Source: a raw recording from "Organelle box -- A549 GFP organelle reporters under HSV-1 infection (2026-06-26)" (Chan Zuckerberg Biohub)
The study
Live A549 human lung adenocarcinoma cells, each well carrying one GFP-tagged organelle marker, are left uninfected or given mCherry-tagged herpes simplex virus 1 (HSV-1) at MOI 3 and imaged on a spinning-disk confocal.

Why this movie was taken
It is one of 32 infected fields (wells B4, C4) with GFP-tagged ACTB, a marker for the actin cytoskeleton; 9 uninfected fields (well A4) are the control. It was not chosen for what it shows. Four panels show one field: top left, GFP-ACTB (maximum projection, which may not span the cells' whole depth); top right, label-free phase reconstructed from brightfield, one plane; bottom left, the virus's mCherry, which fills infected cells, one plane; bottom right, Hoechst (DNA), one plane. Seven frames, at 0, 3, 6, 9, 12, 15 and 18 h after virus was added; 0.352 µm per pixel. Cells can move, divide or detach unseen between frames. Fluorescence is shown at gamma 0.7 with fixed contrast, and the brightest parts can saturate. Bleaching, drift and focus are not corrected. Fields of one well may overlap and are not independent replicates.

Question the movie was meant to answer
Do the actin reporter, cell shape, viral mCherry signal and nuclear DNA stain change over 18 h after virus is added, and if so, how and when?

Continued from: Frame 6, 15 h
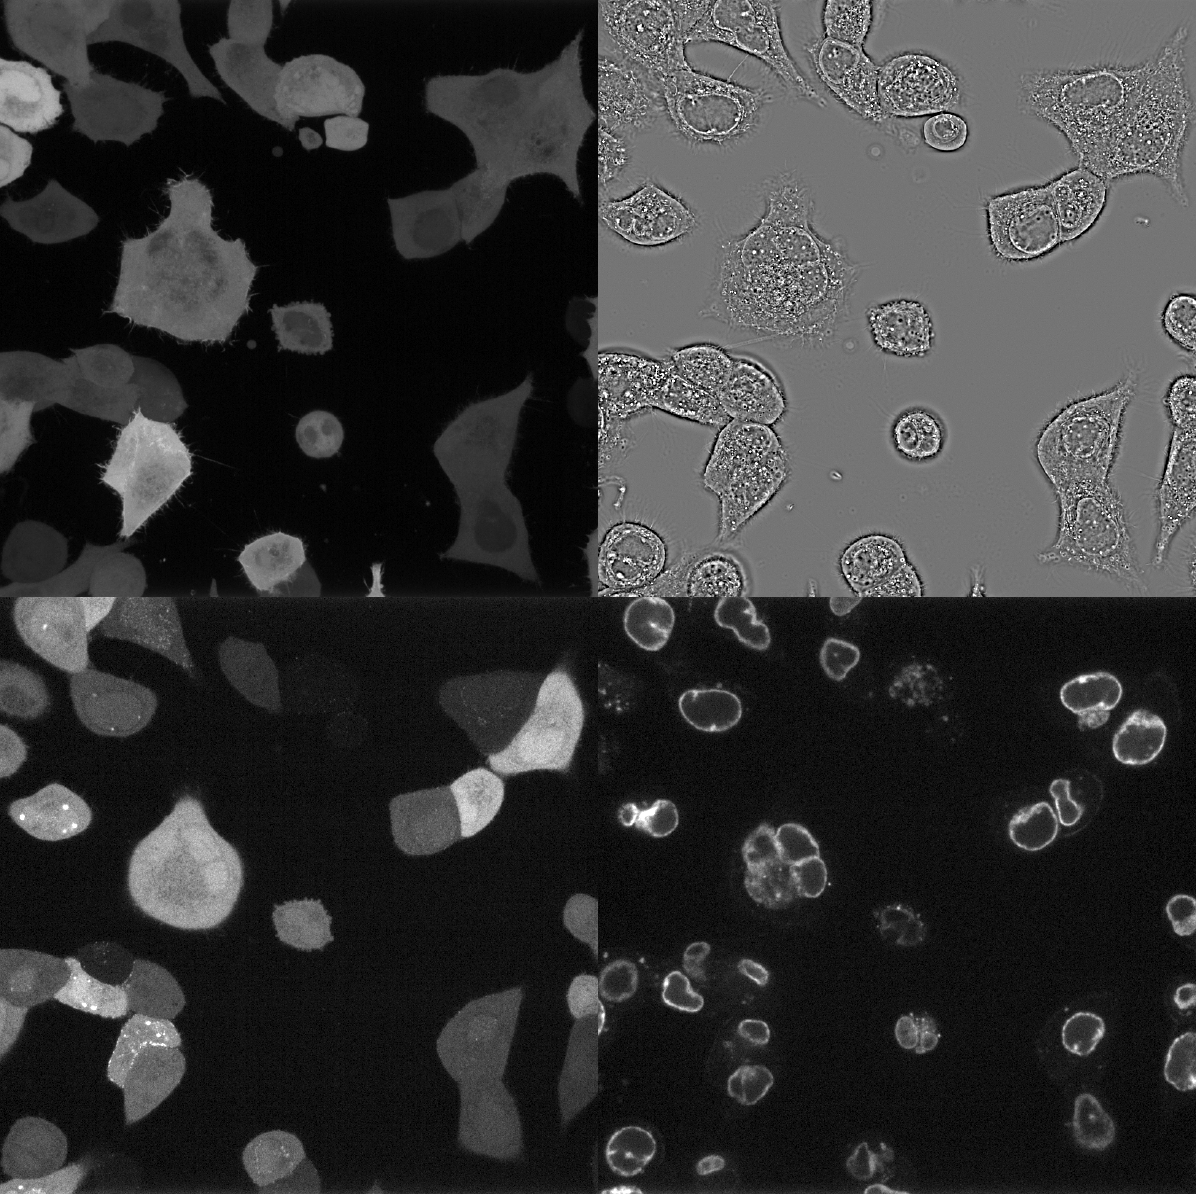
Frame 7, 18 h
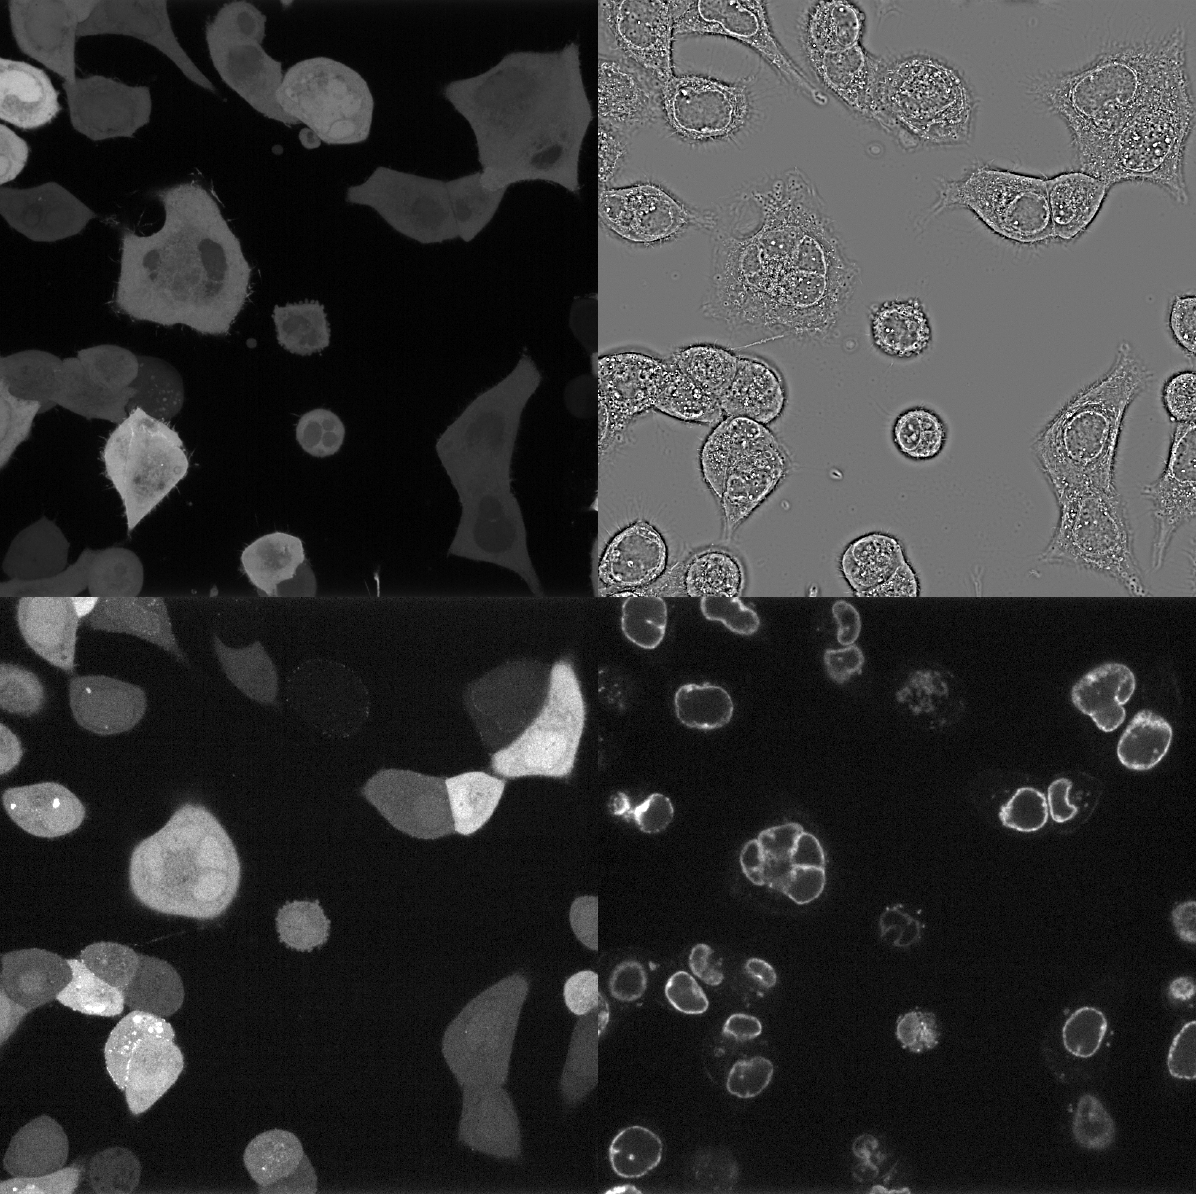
Infection is still building in late cells. The small round cell wedged among brighter neighbours, already dim at 15 h, is now about five times brighter, and both strongly GFP-ACTB-positive cells have roughly doubled or more in mCherry. Spread from neighbours or slow first infection could explain the small cell's delay. Similar puncta now ring the upper cell with scattered Hoechst, whose interior stays near background; they could be particles on its surface. That cell has enlarged and its GFP-ACTB-dark vacuoles have grown as the larger fragment beside it disappeared, so it may have taken up the fragment or spread over it.

In the large cell, at least two nuclei stand out as dark in GFP-ACTB, some hold more mCherry than the cytoplasm, and their Hoechst rims stay separate, strengthening the multinucleate reading. Sharp mCherry steps elsewhere still argue against widespread fusion.

Actin-driven spreading continues: the left cell of the formerly rounded pair near the upper right has pushed out a pointed protrusion. The isolated round cell stays mCherry-negative, and its lobed, speckled DNA has looked similar since 0 h, so it shows no late nuclear change. By 18 h, rising mCherry and marginal chromatin are common, while shape changes go both ways, without general collapse.

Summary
A549 cells use actin to hold their shape, adhere and move, while HSV-1 uses their nuclei to express and copy its genome. At 0 h mCherry is at background, most cells are spread, and some already bleb. By 3 h many have contracted or rounded, trailing probable retraction fibres, and one angular cell shows the first faint mCherry. GFP-ACTB cover falls from about 60% to a third of the field by 6 h, while in three uninfected fields it rises to 75–85% by 18 h. At 6 h mCherry appears in several cells and some nuclei show Hoechst rims around dim interiors. By 9 h both are widespread, consistent with replication compartments pushing host chromatin outward, as in other HSV-1-infected cells (PMC6832731). From 9 to 15 h mCherry rises further while many cells flatten again, so contraction is partly reversible and high viral expression does not prevent actin-driven spreading. From 12 to 18 h late cells switch on mCherry, by slow infection or spread; one large cell comes to look multinucleate, and a right-hand pair probably fuses. No mitosis is seen here, although dividing cells appear in all three uninfected fields. A few cells stay rounded or mCherry-negative. No general collapse occurs by 18 h.

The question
Largely answered. Viral mCherry clearly changes: background at 0 h, one faint cell at 3 h, several at 6 h, most at 9 h, and mostly brighter through 15–18 h. Hoechst shifts from textured to rimmed in most nuclei between 0 and 9 h and stays rimmed; no measured nucleus in two uninfected fields became rimmed, so focus alone does not explain it. Shape contracts by 3–6 h, then many cells respread from 9 h. A second field of this well contracts on the same schedule, and a field of another infected well does so by 6 h, so the contraction is linked to infection even though it mostly precedes visible mCherry. GFP-ACTB edges change with shape, from blebs to spikes and fibres to smoother or pointed margins, without one common trend. Which viral or host step triggers contraction remains open.

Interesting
1. The large cell starts with two nuclei, loses the outlines of two rounded neighbours by 6 and 9 h, and shows about four clustered nuclei from 15 h. Two right-hand cells lose their twofold mCherry difference as they join at 12 h. Touching cells elsewhere keep sharp mCherry steps. Local virus-driven fusion is likely, without junctions resolved in time. Test: mix two cell populations with different labels, image every few minutes and block viral glycoprotein B.

2. The angular cell expresses mCherry first, yet by 18 h the two brightest upper-right cells, near background at 6 h, are about 2.5 times brighter. Early onset may not predict yield; its already abnormal nucleus could limit expression. I am confident of the difference, not the cause. Test: track single cells across fields and relate onset, final level and starting nuclear state.

3. mCherry puncta line one near-negative cell's contact with a bright neighbour at 9 h, and that cell expresses mCherry by 12 h; puncta also ring a near-negative cell at 18 h that has not yet followed. They could be virus arriving from neighbours; this is tentative. Test: label capsids and add neutralizing antibody or an entry inhibitor after initial uptake.

